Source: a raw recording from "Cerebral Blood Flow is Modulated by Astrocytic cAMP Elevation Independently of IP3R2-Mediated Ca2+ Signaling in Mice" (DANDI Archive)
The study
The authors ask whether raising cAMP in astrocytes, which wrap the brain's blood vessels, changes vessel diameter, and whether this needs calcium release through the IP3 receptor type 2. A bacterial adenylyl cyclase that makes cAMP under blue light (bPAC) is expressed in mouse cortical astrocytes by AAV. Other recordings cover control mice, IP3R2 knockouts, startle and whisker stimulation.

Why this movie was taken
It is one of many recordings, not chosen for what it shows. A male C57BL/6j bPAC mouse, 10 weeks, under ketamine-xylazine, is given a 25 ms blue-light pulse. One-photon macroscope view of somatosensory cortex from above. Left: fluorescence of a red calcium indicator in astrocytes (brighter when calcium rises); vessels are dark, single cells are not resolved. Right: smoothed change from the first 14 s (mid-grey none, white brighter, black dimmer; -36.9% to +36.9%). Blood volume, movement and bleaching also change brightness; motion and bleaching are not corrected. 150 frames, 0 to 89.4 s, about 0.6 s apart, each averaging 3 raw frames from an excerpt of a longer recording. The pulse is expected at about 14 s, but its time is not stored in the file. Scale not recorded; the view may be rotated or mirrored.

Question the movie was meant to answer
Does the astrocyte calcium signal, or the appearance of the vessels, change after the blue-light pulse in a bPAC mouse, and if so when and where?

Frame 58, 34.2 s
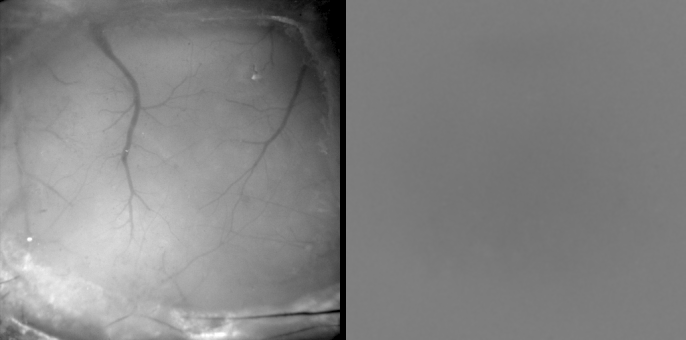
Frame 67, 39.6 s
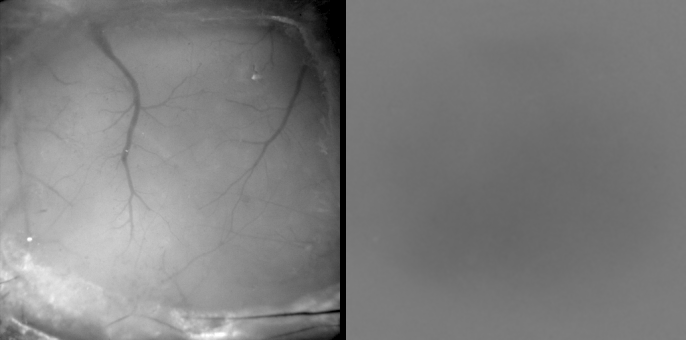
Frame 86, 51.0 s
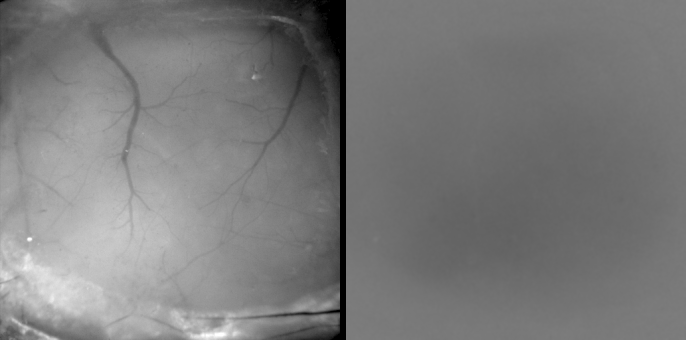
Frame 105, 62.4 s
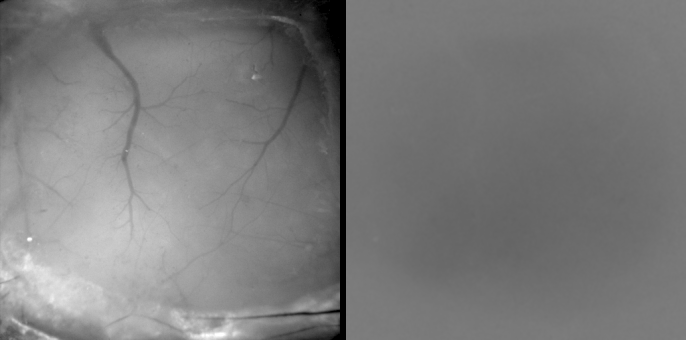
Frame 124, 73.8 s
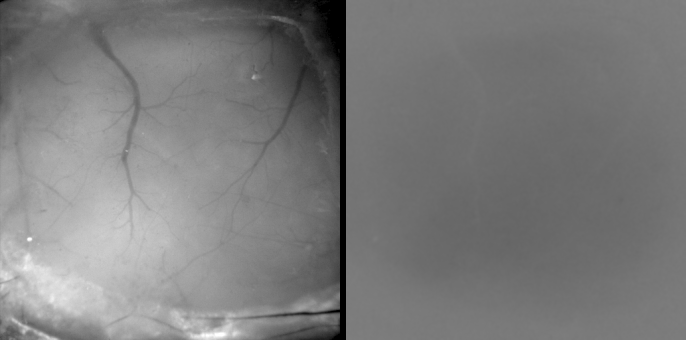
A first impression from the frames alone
Long undershoot follows the surge in the same cortex and outlasts it severalfold. The astrocyte signal falls through its baseline at about 33 s, reaches about 8% below it by 51 s and is still about 7% below at 89.4 s. The surge lasts only about 17 s. The dip roughly follows the surge's footprint, including the weak top area, and exceeds the 3-4% late dimming noted for control mice, so uniform bleaching does not explain it all. Astrocytes could be holding calcium below rest, through slow store refilling or lasting cAMP signalling, or added microvascular blood could be absorbing light. This is a candidate slow after-state of the astrocyte and vessel unit.

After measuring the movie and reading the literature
Astrocyte glow dips below baseline after calcium surge
After a blue-light pulse makes astrocytes in mouse cortex flare with calcium, the same patch then drops below its starting brightness in 4 of 4 recordings from light-sensitive mice and shows no such step in 2 of 2 controls, and in 3 of the 4 it is still dimmer than controls about 55 seconds later; these films cannot tell whether calcium is low, the indicator was used up, or blood is hiding it.

First, what could not be tested: no calcium-insensitive reporter, blood-volume channel, change of imaging light or long recovery exists in these files. Cause is therefore open.

What is seen is a step. When cAMP is raised in cortical astrocytes, the indicator flares for about 16 s, and then the same cortex falls below its starting brightness. In the main movie the core reaches -7.7% at 51 s and is -6.9% at 89 s; the rim falls 2.4 to 2.7%. The dip copies the surge (r=-0.97), including the weak top patch, down to fine mottling (r=-0.75). Drift is negligible. The step appears in 4 of 4 bPAC recordings from 3 animals (4.0 to 11.6 points between 12 and 51 s) and not in 2 of 2 controls, whose matched region fades steadily by 1.5 to 2.2 points.

A matched control region narrows the duration claim. Controls reach -3.3 and -4.2% by 87 s, so the excess persists in only 3 of 4 recordings; 0019, at -3.7%, has rejoined them. In the main movie the excess shrinks from about 5.5 to 3.2 points. Controls also fade most centrally, and bPAC cortex was already fading in the dip's pattern before the surge (r=0.57-0.93). Subtracting that fade as a straight line leaves a dip at 51 s in 4 of 4 but little at 87 s. The line is probably too harsh, since the core barely changes after 51 s.

The meaning is nearly a tie. A footprint match is expected of anything acting on the indicator. The jRGECO1a paper, the nearest I opened, reports strong bleaching only in the calcium-saturated state, which would leave such a step wherever calcium surged. Partial recovery against controls speaks against irreversible loss, and the record names neither indicator nor light dose. Truly low calcium fits equally well. Extra blood fits recovery, but visible large vessels do not widen and dim less than tissue beside them; the latter holds in controls too, and capillaries are unresolved. I put indicator loss at 36%, low calcium 30%, blood 22%, others 12%.

Averaging three frames cannot create a 20 s step; the excerpt hides what preceded it. The source paper was not retrievable and may plot this. What would be new, a graded calcium dip after a cAMP pulse, is unproven.

Decisive: halve the imaging light, use a calcium-insensitive red protein, record reflectance, and follow recovery for minutes.

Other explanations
1. Calcium truly below rest (about 30%): store depletion, faster pumping or lasting cAMP signalling. For: surge-locked, fine-grained, and partly recovering against control fade. Against: no measurement separates it from indicator loss; a footprint match is expected of any multiplicative effect on the indicator; the pre-pulse fade already has this pattern.
2. Extra blood absorbing light (about 22%). For: 560 nm excitation is absorbed by blood; occlusion can mimic sensor signals; recovery fits; the paper's title reports a flow change. Against: large vessels show no dilation during the dip in 4 of 4 (width about -0.4 to -2.1%, controls -1.5 to +1.0%), and vessels dim less than adjacent tissue in 4 of 4 (also in 2 of 2 controls, so weak). Capillaries are unresolved.
3. Acid shift or other non-calcium effect on the indicator (about 7%): no test here.
4. Continuing pre-pulse fade, ordinary bleaching or processing (about 5% as the whole cause, larger as a part). Straight-line subtraction leaves -5.0, -4.3, -2.9, -6.0 at 51 s in 4 of 4, but only -2.3, -1.6, -1.4, -1.0 at 87 s (controls -0.45, -0.17 and -0.55, -0.73). The fade is not expected to stay linear, since post-51 s core slopes are near zero in 4 of 4. Averaging 3 frames cannot make a 20 s step; excerpting starts the clip at raw frame 255, so earlier events are unseen and the 14 s baseline may itself be falling.
5. Blue-light photoswitching: published as a transient increase; controls, also given the pulse, show no step.

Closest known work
Nearest opened: PMC4846379 (passages read), calcium-dependent bleaching of jRGECO1a. Same: a loss that follows calcium. Differs: purified protein, known light dose; our indicator is not named. Left as new: a surge-footprint dip after a cAMP pulse in astrocytes in vivo, if it is calcium.
PMC12440239 (passages read): ChR2-stimulated astrocytes; calcium decline under prolonged light attributed to IP3R inhibition, pumps and ChR2 states. Differs: slices, not cAMP, no minute-long dip in the passages read.
PMC6981284 (passages read): in vivo astrocyte calcium returns to basal after 70 s of stimulation while cAMP stays up. Differs: noradrenergic drive; no dip below baseline in the passages read.
PMC10487464 (passages read): Opto-Gq astrocytes; no match for undershoot. Differs: Gq, not cAMP.
PMC12119086 (passages read): haemodynamic occlusion. Same: blood dimming. Differs: GFP and GRAB sensors.
PMC6181368 (passages read): jRGECO1a through skull, less haemodynamic artefact expected. Differs: neurons.
PMC8451082 (passages read): DREADD astrocytes; events return to baseline after washout. Differs: slices, no undershoot in the passages read.

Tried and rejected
Surge integral against peak: main r -0.981 against -0.976, no discrimination. Vessel width: no dilation during the dip; deeper, slightly wider profiles at the surge peak follow from brighter surroundings (inference). 0014 against 0013 baseline as proof of lasting loss: set aside, illumination and offset unknown. Fine-scale match as proof of low calcium: rejected, since indicator fraction multiplies both maps. First control 'core' ROI: replaced by a matched central ROI, which made the late excess smaller and removed it in 0019. Last literature search refused, limit reached.

